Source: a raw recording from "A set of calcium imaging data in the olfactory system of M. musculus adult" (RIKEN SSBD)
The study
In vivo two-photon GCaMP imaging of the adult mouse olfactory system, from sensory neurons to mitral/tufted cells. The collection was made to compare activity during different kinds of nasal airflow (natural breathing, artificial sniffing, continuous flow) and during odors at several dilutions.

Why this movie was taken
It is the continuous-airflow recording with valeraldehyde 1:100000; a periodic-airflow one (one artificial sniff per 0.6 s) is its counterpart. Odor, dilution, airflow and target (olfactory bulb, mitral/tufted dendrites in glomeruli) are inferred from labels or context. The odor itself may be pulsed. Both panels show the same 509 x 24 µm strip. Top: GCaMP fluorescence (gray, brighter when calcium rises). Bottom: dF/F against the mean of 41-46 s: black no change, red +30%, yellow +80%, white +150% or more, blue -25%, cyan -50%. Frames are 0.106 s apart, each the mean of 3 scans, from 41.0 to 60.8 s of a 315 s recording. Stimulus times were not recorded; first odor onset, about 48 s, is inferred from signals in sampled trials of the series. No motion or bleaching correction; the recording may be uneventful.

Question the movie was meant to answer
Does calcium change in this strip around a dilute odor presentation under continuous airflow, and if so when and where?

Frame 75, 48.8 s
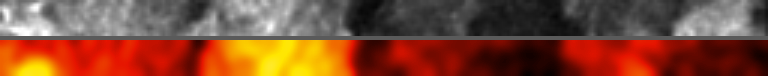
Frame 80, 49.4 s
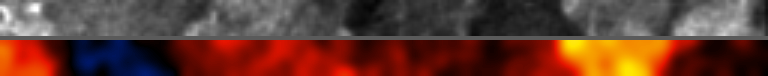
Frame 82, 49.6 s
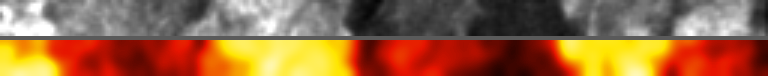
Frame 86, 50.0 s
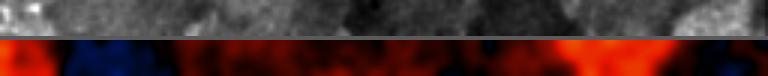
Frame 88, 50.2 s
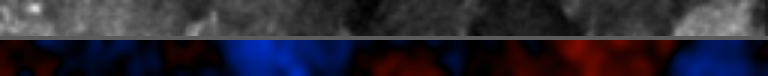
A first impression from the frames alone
Two separate odor-time volleys about 0.6 s apart, then none, under nominally continuous airflow. Seen: tufts rise from 48.8 s, partly empty, rise again to a second peak near 49.7 s and are not driven a third time. Known: steady flow should weaken sniff pacing. The notes report a similar pair in the paced-sniff counterpart. Inference: either the odor reached the nose in pulses, or a residual breathing cycle gated a short odor presentation. Adaptation or inhibition could also end the train after two cycles. Each option changes what 'continuous flow' means in this dataset.

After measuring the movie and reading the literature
Two odor bursts probably mirror pulsed odor
In the one odor presentation shown under steady nasal airflow, seven of seven imaged patches of the mouse olfactory bulb brightened twice about 0.65 s apart (weakly in one) and then stopped, probably because the odor itself came in pulses, though the odor timing was not recorded.

What is untested comes first: no odor-valve, nasal-pressure or breathing trace, clean-air trial or second presentation is supplied, so the cause of the volleys is inferred from one event.

What is seen is firm. Seven of seven domains peak twice between 48.6 and 50.0 s at a 2-SD criterion and six of seven at 4 SD; the exception has only a weak second hump. Peaks are 0.58-0.72 s apart, up to 3.2 dF/F against a baseline SD of 0.09. No domain shows a third drive peak above 4 SD at 50.0-50.6 s for any decay time tried, though that limit is loose in B and D, and F has a small later bump at 50.74 s. Averaging three scans per frame cannot make a 0.6 s gap; the 20 s excerpt does hide the later presentations. Motion, repeated frames and saturation do not explain the pair.

What paced it? In the paired paced-sniff movie all seven domains follow the 0.6 s sniff without odor; here that strong rhythm is gone (shared 1.67 Hz amplitude 0.006 against 0.222). A stricter test nevertheless found weak power at 1.56 Hz before odor and 1.40 Hz after it (p 0.010 and 0.031), and injected rhythms of 10% or less of the paced one could not be told from it. A weak leftover cycle therefore stays possible. Its pre-odor phase points to the trough, its post-odor phase to the volleys, so phase does not settle it. An intrinsic rebound fits poorly with troughs aligned in six of seven domains. Adaptation explains smaller second volleys but no gap.

I favour odor arriving in two pulses, about 70%. Waveforms resemble those of the paced movie (r 0.87-0.99 in six domains tested), and B's sniff peaks there are reduced for two cycles only. Against it, B is excited by both volleys here, which fits airflow that also pulses with the odor line (12%); odor input or stray light would also do.

The nearest opened paper shows mouse mitral and tufted cells following odor pulses at 2 to 20 Hz with delivered flow held nearly constant (PMC9145232). Steady clean nasal flow gave no slow rhythm in rat (PMC3027679). The record warns that odor may be pulsed; the likely source, Iwata et al. 2017, could not be read. What remains new is one example whose stimulus is inferred. The valve record, or a concentration trace with the other five presentations, would decide it.

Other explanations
1. Airflow also pulses while the odor line is open. For: flow-following B is excited at both volleys (0.69, 0.51). Against: odor input or stray light from neighbours could do this. Untested; about 12%.
2. Residual breathing or pump cycle gates a steady odor. For: the weak pre- and post-odor components near 1.4-1.56 Hz (AR(1) p 0.010 and 0.031) and post-odor phase near the volleys; a rhythm of 10% or less of the paced one cannot be excluded. Against: pre-odor phase points to the trough, frequency differs between epochs, domain phases scatter at 1.67 Hz (R 0.26 and 0.44 against 0.95), and a weak modulation would have to cut the odor drive nearly to zero between volleys. About 9%.
3. Intrinsic rebound or slow inhibition splits a steady odor response. For: undershoot in C, G and A; smaller second volleys in 7 of 7 domains. Against: aligned troughs in 6 of 7; second volley 88-95% in A, C, F. About 5%.
4. Adaptation ends a longer train. For: second smaller in 7 of 7, strongly in D and E (0.56, 0.46). Against: it makes no gap; A, C, F hardly decline before stopping. About 3%.
5. Motion, splice or scaling artefact: checks negative. Under 1%.

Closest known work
Nearest: PMC9145232 (opened in passages). Mouse mitral/tufted cells follow odor pulses at 2 to 20 Hz, with opposed odorless valves keeping airflow about constant and blank trials as control. Same: pulsed odor in roughly constant delivered flow drives pulsed bulb output. Differs: naturally breathing mice, electrophysiology, no steady intranasal flow. Left as new: only this single two-pulse example in glomerular calcium under steady nasal flow, with the pulsing itself inferred.
PMC3027679 (opened in passages): rat, continuous clean nasal flow gave no slow LFP rhythm. Same: steady flow removes the strong rhythm. Differs: the continuous test was clean air.
PMC7378796 (opened in passages): bulb neurons lock to sniffs. Differs: no pulsed odor in steady flow in what was read.
PMC8578712 (opened in passages): inhalation-linked transients at 2 Hz artificial inhalation. Differs: pulsed flow.
PMC8127944 (opened in one passage): bulb responses to natural plumes. Differs: fluctuating plume, no steady flow control in what was read.

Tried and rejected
First version claimed no coherent rhythm outside odor, setting aside white-noise shuffle p values. The stricter AR(1) test came out partly against that: weak components before (1.56 Hz, p 0.010) and after odor (1.40 Hz, p 0.031); the claim is narrowed to 'no strong rhythm'. The pre-odor autocorrelation at 0.635 s is 0.23, AR(1) p 0.072. Two frequency-band tests were made per movie without multiple-test correction.
First version counted the paced-movie pair in six of seven domains; at 3-4 SD it is 5 of 7.
Estimated drive near zero between volleys depends on decay time.
Cross-movie amplitude ranking: first peak rho 0.64, p 0.12, not significant; second-peak rho 0.89 is contaminated by B's next sniff peak and is not used. The automatic second-peak pick for B in the paced movie, 50.04 s, was the next sniff and was discarded.
Registration found no motion large enough to matter.

